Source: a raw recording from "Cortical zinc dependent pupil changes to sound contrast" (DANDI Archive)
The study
Awake head-fixed mice hear random chords of equal mean level but low or high contrast (narrow or wide spread of sound levels) while auditory cortex is imaged and the pupil filmed. The authors ask whether contrast changes pupil diameter and whether this depends on synaptic zinc, using the zinc chelator ZX1 or vehicle, and mice lacking the vesicular zinc transporter ZnT3.

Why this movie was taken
It is one of many trials across genotypes and treatments, not chosen for its content. Female ZnT3 knockout AA0341, 55 days old, baseline before any chelator. Right auditory cortex, two-photon, 5 frames/s, 170 frames, 0 to 33.8 s. Viral GCaMP6f (CaMKII promoter, mainly excitatory neurons) brightens as calcium rises. Left: fluorescence. Right: dF/F against each pixel's 25th percentile, black -9.8%, white +85.9%; field-wide mottling can be depth shift. No sound 0-4 s; high contrast (40-70 dB) 4-14 s; low contrast (50-60 dB) 14-24 s; no sound afterwards. Authors' motion-corrected copy, smoothed over three frames, border cropped. Scale not recorded; orientation may be rotated or mirrored; the eye is not shown and no pupil values are given.

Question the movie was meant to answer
Does calcium activity in auditory cortex change with sound or its contrast in a mouse without synaptic vesicle zinc, and if so when and where?

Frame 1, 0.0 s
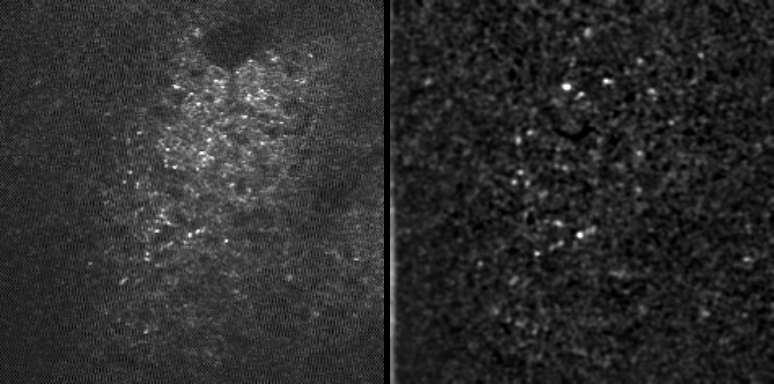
Excitatory neurons of the right auditory cortex, reported by GCaMP6f, sit in a dense patch of virally infected cells and processes that thins out toward its edges. The dark gap at its upper margin is probably a blood vessel, which holds no indicator and shadows the tissue below. In normal cortex, thalamic and local glutamatergic input drives these cells and inhibitory interneurons limit their firing. Spike bursts open voltage-gated calcium channels, and GCaMP6f brightens within a fraction of a second and fades more slowly. In other work, many cortical glutamatergic terminals also load zinc through ZnT3; its release raises the gain of sound responses in excitatory neurons of auditory cortex and lowers it in some interneurons (PMC5876454). This mouse lacks that vesicular zinc, so the trial asks how its circuit handles sound onset, then a switch from high to low contrast at equal mean level.

No sound is playing yet, and the network is in sparse ongoing activity. Only scattered spots exceed their own baselines, including a few along the lower-left part of the patch, while most of the bright patch stays near baseline. Resting brightness therefore mostly reflects indicator expression and resting calcium. The spots are narrower than the larger dark gaps in the patch, which are probably unlabelled cell bodies, so they are more likely pieces of neurite or boutons than whole somata. They may carry spontaneous transients, though one frame cannot separate these from noise or slight depth shifts.

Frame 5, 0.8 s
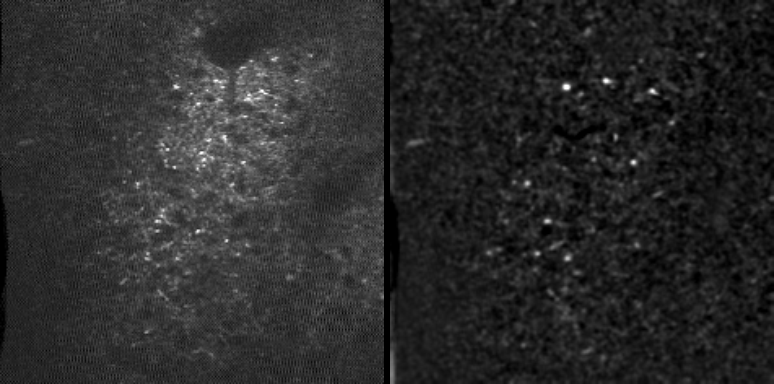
The tissue itself is moving during this silent interval, so only part of the change can be credited to neuronal calcium. The vessel's narrow downward branch becomes sharper, a streak-like process appears near the left margin, and the empty margin left by motion correction bows inward there, which shows that the brain slid sideways and was realigned. One lower-left spot now has a dark partner beside it, as expected when a bright structure shifts. Small movements of the awake mouse, or the brain pulsing beneath the window, could bring different neurites and cells into the plane.

Against this, activity stays sparse and uncoordinated. Three spots just below the vessel persist or strengthen, and a lower-left spot brightens from about 0.4 s, while the brightest part of the nearby chain fades. Individual structures may be holding or clearing calcium after spontaneous bursts, but focus shifts could produce the same exchange. This weakens the earlier reading of the chain as transients. Nothing suggests a population-wide event before sound onset.

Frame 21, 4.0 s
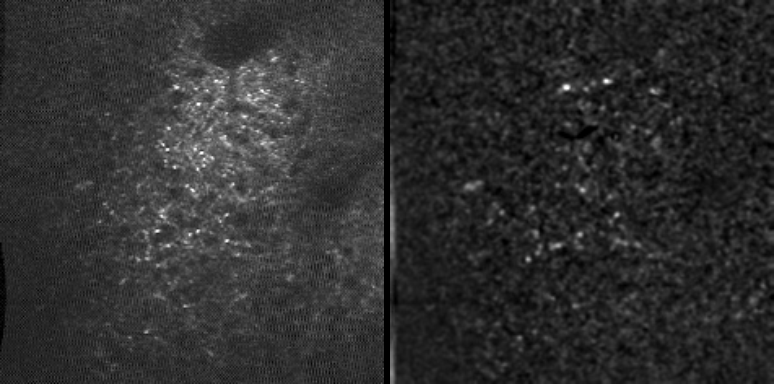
Through most of the silence, the excitatory network remains sparsely and asynchronously active, with different small structures taking turns. A spot in the upper patch is strong at 1.4-1.8 s and mostly gone by 2.4 s. Another, between two persistent spots below the vessel, peaks around 3.0-3.4 s and has nearly faded by 4.0 s. These lifetimes fit GCaMP6f signals from brief spontaneous bursts, probably in short stretches of neurite.

Motion still competes with that reading. A chain of spots low in the patch and a thin oblique line in its middle become clear at 3.0-3.4 s, either as calcium rises along neurites or as neurites enter the plane. A curved streak stays below its baseline throughout, suggesting a structure that is better focused later.

At 4.0 s the whole patch begins to brighten. Mean signal in its upper and lower parts climbs from about 1-1.5% above baseline at 3.6 s to about 4.5%, with fine mottling everywhere between the spots. Because each frame is blended with its neighbours, this is probably the leading edge of a change that starts with the sound. Calcium entering the neuropil as thalamic input arrives would do this. A sound-triggered movement that shifts the plane could contribute.

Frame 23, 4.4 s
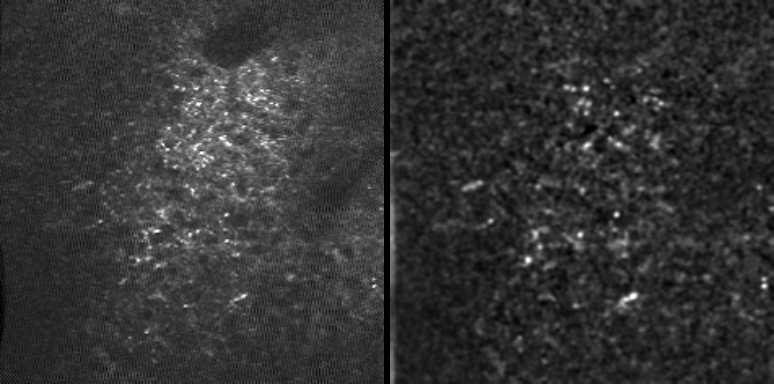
Within the first 0.4 s of the high-contrast chords, the excitatory network brightens across the whole patch. Mean signal over the field rises from about 1% before sound to 6.4% at 4.4 s, and about four-fifths of the patch gains brightness while almost none loses it. Thalamic drive at sound onset, opening calcium channels in many axons and dendrites at once, could raise neuropil calcium this fast, and GCaMP6f can follow; the three-frame smoothing blurs onset by about one frame.

On top of this, particular structures step up far more. A short oblique process low in the patch, barely detectable at 4.0 s, appears at 4.2 s and strengthens by 4.4 s. A pair of spots at the right margin does the same, and two lower-left spots and several in the upper patch rise with them.

The plane is probably also shifting. Two spots just below the vessel that were strong in silence dim together, the process near the left margin becomes crisper, and the texture of fine processes changes. Sideways motion is no larger than during silence, but a depth shift would not show that way. In other mice, sounds can trigger small movements (PMC13326863), so a broad auditory response is likely here but not cleanly separated from sound-triggered motion.

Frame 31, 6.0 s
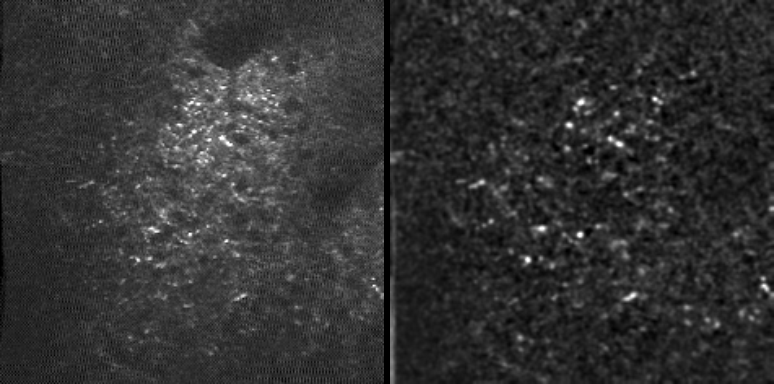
During the next 1.6 s of high-contrast chords, the population signal peaks and then relaxes while the sound goes on. Field-wide brightness tops out near 7% above baseline at 4.6-4.8 s and falls to about 5% by 6.0-6.2 s. A burst of firing at onset followed by adaptation, synaptic depression and inhibition would give this shape, with calcium pumped out as firing drops. Meanwhile the altered texture of fine processes persists instead of reverting, so a plane that moved and simply came back cannot explain the decline.

The low oblique process follows the same course: bright at 4.6 s, with a longer, thin tail at 5.0-5.2 s, then dimmer by 5.8-6.0 s. It could be a neurite's onset transient, or a neurite tilting through the plane.

Other structures last longer. Several lower-left spots remain bright, with one strengthening by 5.0 s, as repeated firing or a lasting change in focus would produce. The topmost pair below the vessel fades, other upper-patch spots persist, and a loose group appears toward the lower right. Tissue movement continues: the process near the left margin breaks from one thick streak into thinner segments, and the motion-corrected margin bows inward around 5.2 s.

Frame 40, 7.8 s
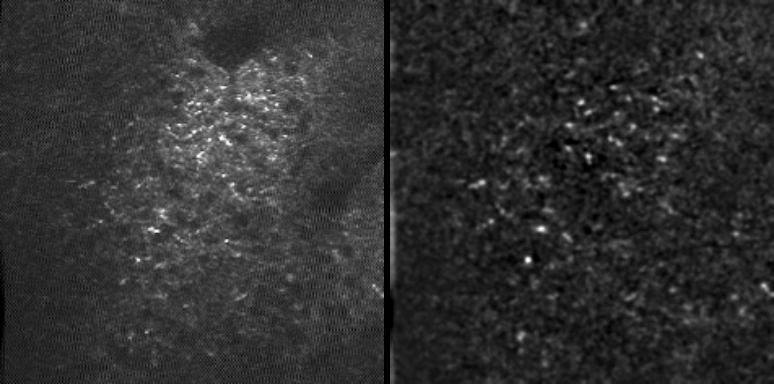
The population signal settles onto a plateau as the high-contrast chords continue. Field-wide brightness falls from about 5% at 6.2 s to about 4% by 7.0 s and then holds, still well above the 1% of the opening silence. Cortical firing that adapts after onset but is kept up by ongoing chords would do this, and so would a lasting depth shift.

The thinning is clearest low in the patch. One compact spot there holds its signal through 6.8 s and is gone by 7.2 s, while two neighbours toward the left stay bright. The neurite may have stopped firing and cleared its calcium, since GCaMP6f can fall this fast. A short process just below it emerges around 6.6 s, peaks near 6.8 s and is lost by 7.6 s, so a local focus shift could explain both. The low oblique process and the loose lower-right group also fade, whereas the right-margin pair only fluctuates and stays bright.

In the upper patch, several spots weaken while a diffuse cluster on its lower side rises at 7.6-7.8 s. Beside it, a spot with dark neighbours indicates continuing tissue movement, so sound-driven adaptation is the better reading for the broad decline than for any single spot.

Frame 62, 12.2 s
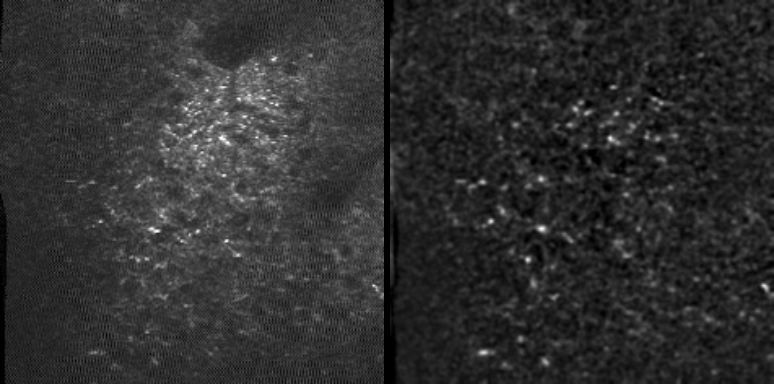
The excitatory network stays raised under the high-contrast chords and has a second, smaller broad rise. Field-wide brightness lifts from about 4% at 8.6 s to 5.6% at 9.2 s, stays near 5% until about 10.8 s and is back to 4% by 11.4 s. The random chords do not change their statistics then, so a chance run of effective chords, a shift in arousal or movement could each explain it.

The clearest local event comes first. In the upper patch, an incomplete ring around a dark centre intensifies by 8.6 s, together with a spot beside it. The ring remains at 9.2 s, weakens by 10.0 s and breaks into faint spots by 10.8-11.4 s. This could be one excitatory soma, because GCaMP6f largely stays out of the nucleus, whose calcium rises with a burst and is then pumped out. But the tissue just below it falls under baseline at 8.6 s, so neuropil around an unlabelled soma may instead have moved into focus.

Two lower-left spots and a short oblique process between them and the patch stay elevated, as sustained firing or a lasting depth change would allow, and the right-margin pair remains bright. New spots near the lower edge at 12.2 s have no matching sound transition.

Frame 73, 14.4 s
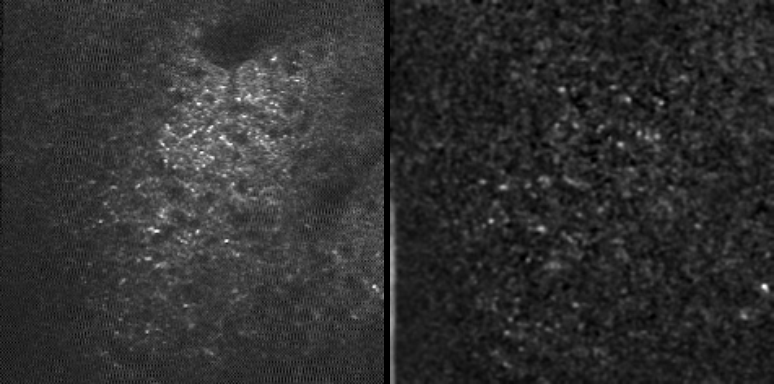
The switch to low contrast at 14 s brings no change in the population signal: field-wide brightness is near 4.1% on both sides of it through 14.4 s. Equal mean level may leave total drive to the network much the same. What does subside is a set of bright small structures. A spot beside the short oblique process, in the same place as the compact spot that was bright until 6.8 s, peaks at 13.6 s, is weaker by 14.0 s and almost gone by 14.4 s. A spot in the upper patch fades at about the same time. Firing that stops, followed by calcium clearance, would produce this. But the decline starts before or right at the switch and is no larger than others in the trial, so it is not good evidence of a contrast response.

Thin neurites also take turns. The oblique process gains a lower extension around 13.0-13.2 s, a short beaded segment further down lasts from 12.6 to 13.2 s, and a long fine process shows at 13.6-14.0 s, then disappears. Calcium could invade each one, but the margin of the motion-corrected image shifts repeatedly, so neurites passing through the plane are at least as likely. The right-margin signal persists across the switch. The lower-edge spots vanish by 12.6 s.

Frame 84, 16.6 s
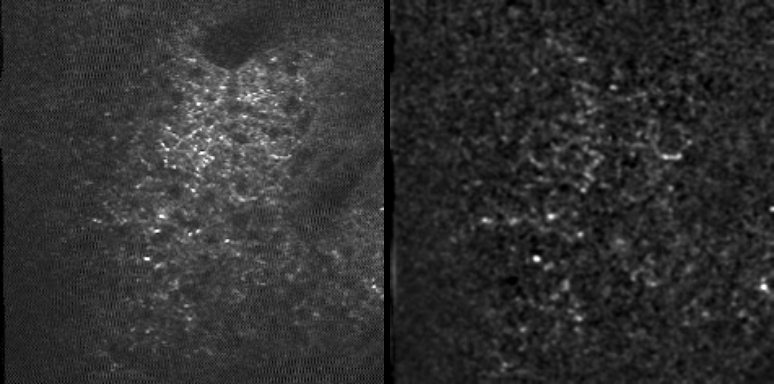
Under low contrast the population signal holds its plateau, between about 4% and 5% of baseline, while two compact sources in the lower part of the patch rise one after the other. The first grows from about 15.6 s, peaks near 16.2 s and is much weaker by 16.6 s, while the second, faint at 16.2 s, is strong by 16.6 s. The first occupies the same place as the spot that was bright until 6.8 s and again at 13.6 s, so one neurite is probably becoming active again or repeatedly returning to the plane. Starting more than 1.5 s after the switch and out of step, the two sources look more like ongoing activity than a contrast-onset response.

In the upper patch, a curved rim around a dark centre appears by 16.2 s and strengthens, joined at 16.6 s by a mesh of fine outlines. This could be rising calcium in neuropil around unlabelled somata, but a patch near the second source falls below baseline, so a depth shift is at least as likely. The right-margin signal persists, again showing no clear dependence on contrast.

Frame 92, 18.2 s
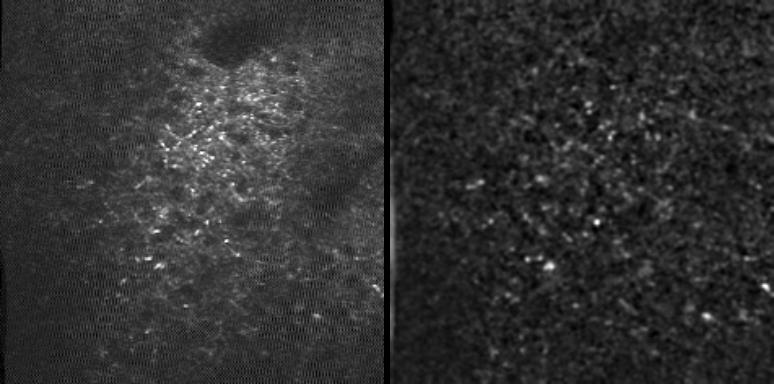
Under low contrast, excitatory signals are handed from one set of small structures to another, with no net recruitment of the network. In the lower-left patch, the source that was strong at 16.6 s fades by 17.2 s while a spot right beside it grows, dominating from 17.4 s through 18.2 s. Two neurons bursting in turn could do this, but so could neurites of one cell tilting through the plane, which weakens my reading of these sources as bursts.

The wider exchange favours movement. The upper rim and mesh dissolve, a beaded, neurite-like row on the left fades, and the tissue that was below baseline recovers, while a short oblique process appears above the row and a long fine one beyond the upper patch.

A compact spot in the lower middle, brightest near 17.6-18.0 s, and another at lower right that holds are better candidates for local calcium in a bouton or dendrite. Neither is timed to a sound transition.

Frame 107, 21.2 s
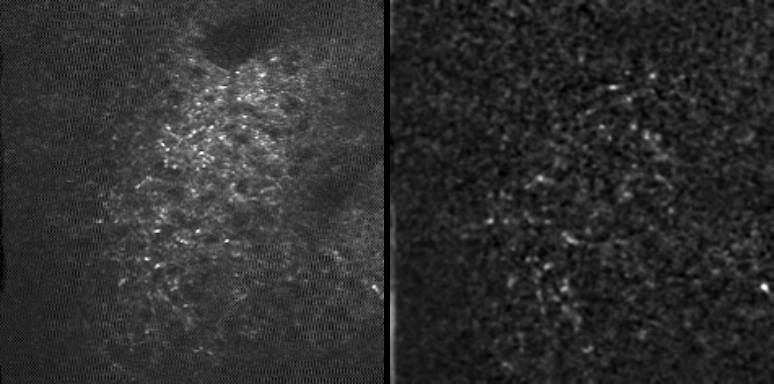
The excitatory network still shows no broad recruitment under steady low contrast; thin processes dominate the changes. The compact lower-middle source is gone by 18.8 s and the lower-right one nearly so by 19.2 s, as clearing calcium would allow. Between them and the lower-left spots, a beaded, curved chain assembles at 18.8 s, is strongest at 19.2 s and breaks up by 20.2 s, leaving one short segment through 21.2 s. Calcium may have spread along one neurite, or the neurite may have tilted through the plane.

Movement is favoured: several nearly parallel fine processes appear together in the lower patch at 20.8-21.2 s, as another line emerges below the vessel. This weakens my preference for the two compact sources as local calcium. At 20.2 s a faint oblique line leads to the persistent right-margin signal, which may therefore be part of a neurite. None of this follows a sound transition.

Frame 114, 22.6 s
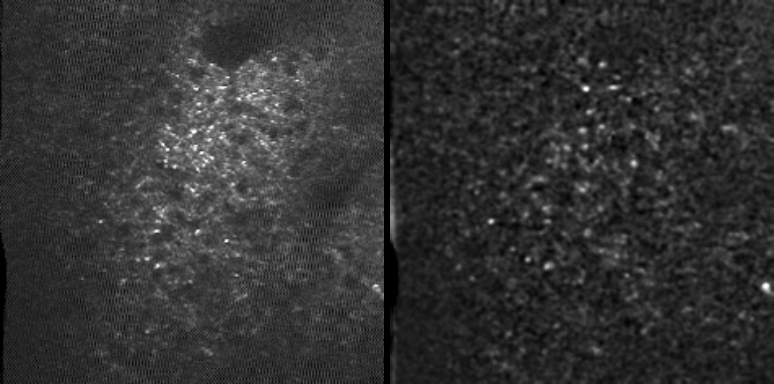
Late in the low-contrast chords the excitatory network begins a broad rise. Field-wide brightness climbs from 3.8% at 21.2 s to 4.9% by 22.2 s and 5.8% by 22.6 s, strongest in the upper patch, where diffuse mottling and many small spots appear. The chords keep the same contrast, so the sound statistics do not explain it. A change of arousal, a movement of the mouse, or slow recovery of responsiveness under low contrast could.

Thin processes are exchanged at the same time. The parallel fine processes in the lower patch fade together by 21.6 s. By 22.0 s a longer curved process crosses the middle of the patch and an oblique one runs through the persistent spot at its left edge. Both are largely reduced to isolated spots by 22.4 s. Calcium could invade and clear from separate neurites this fast, but their shared timing, together with the motion-corrected margin bowing inward from 22.2 s, shows that the tissue is moving.

The short segment left from the beaded chain also disappears by 22.4 s. A compact spot below the vessel rises by 22.0 s and holds through 22.6 s. The right-margin signal persists.

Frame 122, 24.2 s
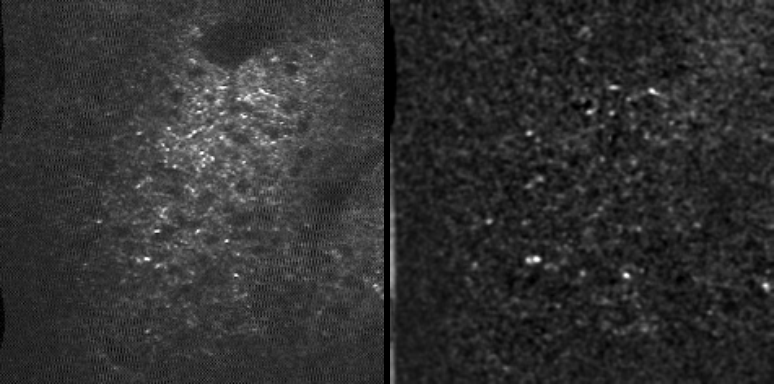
The excitatory network's broad rise crests before sound ends, then collapses as the low-contrast chords stop. Field-wide brightness holds near 6.5% from 22.8 to 23.6 s, almost as high as at sound onset, then drops to 5.8% at 23.8 s, 5.1% at 24.0 s and 4.6% at 24.2 s. The turn comes within about a frame of sound offset, given the smoothing. Loss of acoustic drive, with GCaMP6f fading as calcium is cleared, would explain it. The crest is not tied to a sound transition, and its own decay could have begun by chance.

In the upper patch the mottling is widespread through 23.6 s and much thinner by 24.0 s, when the compact spot below the vessel is also lost. The long-lasting right-margin signal starts to weaken at 24.0-24.2 s.

A few compact sources do the opposite. A lower-left pair is clear by 24.0 s and strong by 24.2 s, and a lower-middle spot, present since 23.2 s, strengthens. Bursts in a few cells remain possible. Movement is a strong rival for these: a beaded process below the vessel replaces other fine lines, and a nearby spot gains a dark partner.

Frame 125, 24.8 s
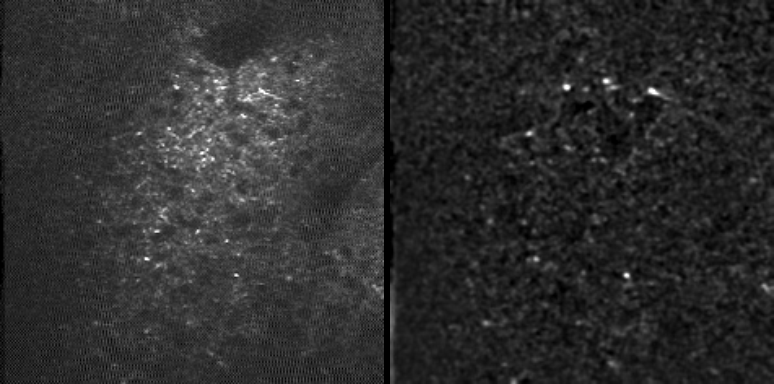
In the first 0.8 s of silence, the excitatory network dims across the whole patch. Field-wide brightness falls from 5.1% at 24.0 s to 2.9% by 24.8 s, with two-thirds of the patch losing signal, as expected if firing driven by the chords stops and calcium clears. The right-margin signal, bright since sound onset, drops quickly as well. The lower-left pair dims by 24.6 s and is nearly gone by 24.8 s.

A few structures just below the vessel do the reverse. Two compact spots there are faint or absent at 24.2 s, emerge at 24.4 s and are strong by 24.6-24.8 s. They sit where two spots were bright throughout the opening silence and dimmed at sound onset. A neighbouring process, already bright at its head, gains a tapering tail, as a neurite would if calcium spread along it or more of it entered the plane. Some auditory cortical neurons fire at sound offset in other work (PMC13725235), and sound can also suppress cells that recover in silence.

The tissue just beneath these spots, however, falls further below baseline as they rise, and the vessel's branch becomes more distinct. The plane is therefore probably returning toward its earlier depth, and part of the broad dimming may come from that. The lower-middle spot persists across offset.

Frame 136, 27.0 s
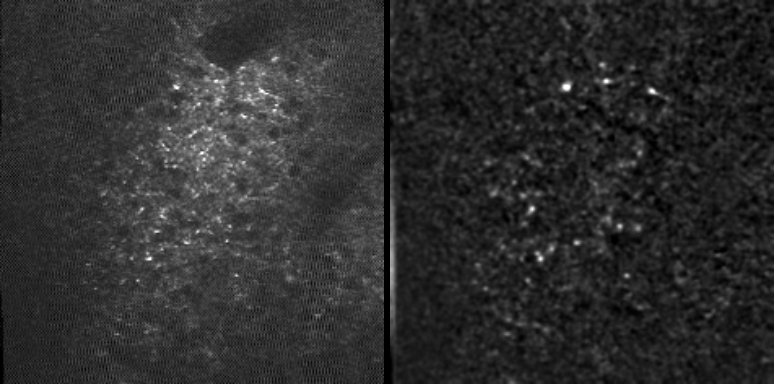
About 1.6-3 s into silence, the excitatory network's overall signal stays low, near 3%, while more scattered structures become active in the middle and lower patch. They do not rise together and come too late for a simple offset response. A lower-patch spot appears by 25.6 s and holds through 27.0 s. Another, farther left, is clear by 26.0 s, and a tight cluster near it emerges only at 27.0 s. Staggered spontaneous bursts in different neurites could do this.

Just below the vessel, two spots bright at 24.8 s weaken or vanish by 26.0 s while a neighbour brightens, then both return by 26.6 s as that neighbour fades. The empty margin of the motion-corrected image bows inward and recovers over the same period, so the tissue slid sideways and probably also left and re-entered the plane. This weakens the suggestion of local offset firing there. The tapering process stays bright throughout, while the vessel's branch blurs by 27.0 s, so the newest lower-patch signals may also reflect depth.

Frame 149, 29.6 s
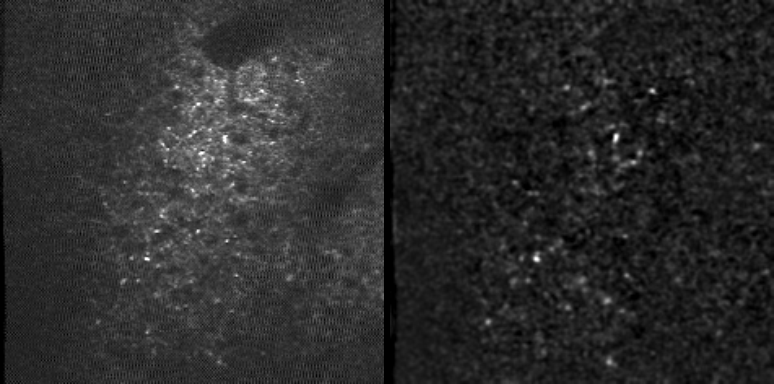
Three to 5.6 s after sound offset, the excitatory network again swaps a few active structures without broad recruitment, too late for a simple offset response. Just below the vessel, two compact spots hold through 27.4 s and have faded by 28.4 s, while the tapering process loses its tail and shrinks to a weak head by 29.6 s. Meanwhile a spot deeper in the upper patch emerges at 27.4 s and stays bright. Calcium clearing from some neurites as another fires would fit, but the vessel's branch sharpens by 27.8 s, so a depth shift could drive this exchange.

In the lower-left patch, the tight cluster is largely gone by 27.8 s, then one strong spot appears almost exactly there by 28.4 s and slowly weakens. A burst followed by calcium clearance is plausible, although its dark partner suggests displacement. A long, beaded neurite below it stands out at 28.8 s, is faint by 29.2 s and is lost by 29.6 s, more likely tilting through the plane than firing.

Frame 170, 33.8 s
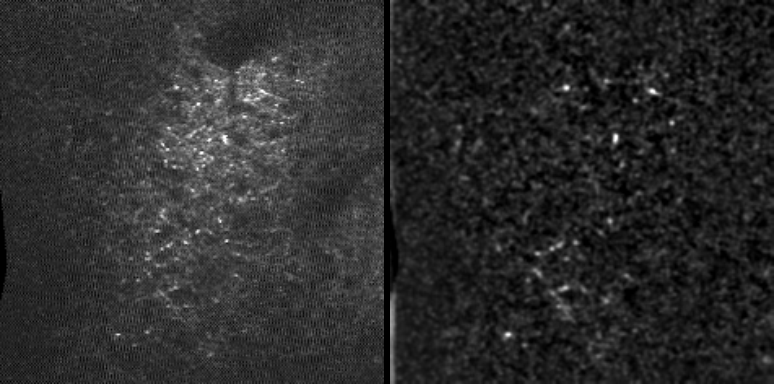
The excitatory network ends the trial much as it began, with scattered structures taking turns in silence and no broad recruitment 5.6-9.8 s after sound offset. Field-wide brightness is about 2%, close to the 1% of the opening silence and less than half its level during sound. In the lower-left patch, the strong spot is gone by 30.4 s and a new group of spots appears by 31.0 s. A long, straight neurite crosses below them at 31.6 s and is lost by 32.4 s. Calcium could invade and clear a neurite this quickly, but sideways shifts of the tissue make passage through the plane at least as likely. A short beaded row then persists to the end, joined by another process at 33.2 s.

In the upper patch, a compact spot holds from 30.4 to 31.6 s while its neighbour dims and recovers, and the tapering process regains a short tail. These returns without sound could be spontaneous firing or refocusing. The texture of fine processes again resembles that of the opening silence more than that of the sound period.

Across the trial, the broad rise at 4.0-4.8 s and the broad fall at 23.8-25.0 s match sound onset and offset, and the contrast switch does not stand out. One motion-affected trial cannot show what missing vesicular zinc changes.

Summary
Sound reaches excitatory neurons of auditory cortex through thalamic and local glutamatergic input, inhibition limits their firing, and spike-driven calcium entry brightens GCaMP6f. In other work, synaptic zinc raises the gain of these neurons (PMC5876454); this mouse lacks that vesicular zinc.

During the opening silence (0-4 s), small structures brightened asynchronously. At high-contrast onset the whole patch brightened: field-wide signal rose from about 1% to 7% above baseline by 4.6-4.8 s, then relaxed to about 4% by 7 s. A low oblique process, a pair at the right margin and two lower-left spots stepped up with it, while two spots below the vessel dimmed. A smaller broad rise came at about 9-11 s. The switch at 14 s changed nothing broad. A late rise reached 6.5% at 22.8-23.6 s, then signal fell to 2.6% by 25.0 s, around sound offset, and stayed near 2%. Many single-spot changes fit neurites moving through the plane as well as calcium transients.

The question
Partly. Calcium signal probably does change with sound: it averages about 4.8% in both sound blocks, against 1% before and 2% after, across the patch. Onset (4.0-4.8 s) is the largest step up of the trial and offset (23.8-25.0 s) the largest broad step down in small structures. Contrast dependence is not shown: the signal was about 4% just before and after 14.0 s, though a weak effect cannot be excluded. The main rival is a sound-triggered movement, since the fine texture also changed at onset and reverted after offset. That shift alone does not explain the decay from 4.8 to 7 s, during which the texture stayed changed, or the late rise, during which it barely altered. A second knockout mouse given the same sequence showed only a small onset rise, and no comparable fall at offset, so one trial cannot generalise. Zinc's role and pupil diameter cannot be judged here.

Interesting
1. The right-margin signal is near zero before sound, bright by 4.4 s, present through both contrasts and lost within about 1.5 s of offset. It could be a neurite with sustained sound drive at equal mean level. Confidence is low because it lies at the field edge and a lasting depth shift would look alike. Centre it, add a structural red marker, and compare many sound and silent trials.

2. Dark, rounded gaps dot the upper patch, clearer at 16.6 and 24.2 s than at 0.0 s. They are probably unlabelled somata or nuclei that exclude indicator. The compact bright spots are narrower than the larger gaps, so much of the signal is probably in neurites, boutons and neuropil. Such small structures change brightness with axial shifts of a few microns (PMC7318612). Confidence is moderate for excluded cell bodies and low for their type. A depth stack with nuclear and inhibitory-cell labels would test this.

3. Two spots just below the vessel are bright in the opening silence, dim within a second of sound onset, stay mostly low through both contrasts and return 0.4-0.6 s after offset. They could be neurites suppressed by sound, or structures lying in the plane only when the mouse is in its quiet posture. Confidence is low. Track depth, locomotion and pupil together, including trials without sound.

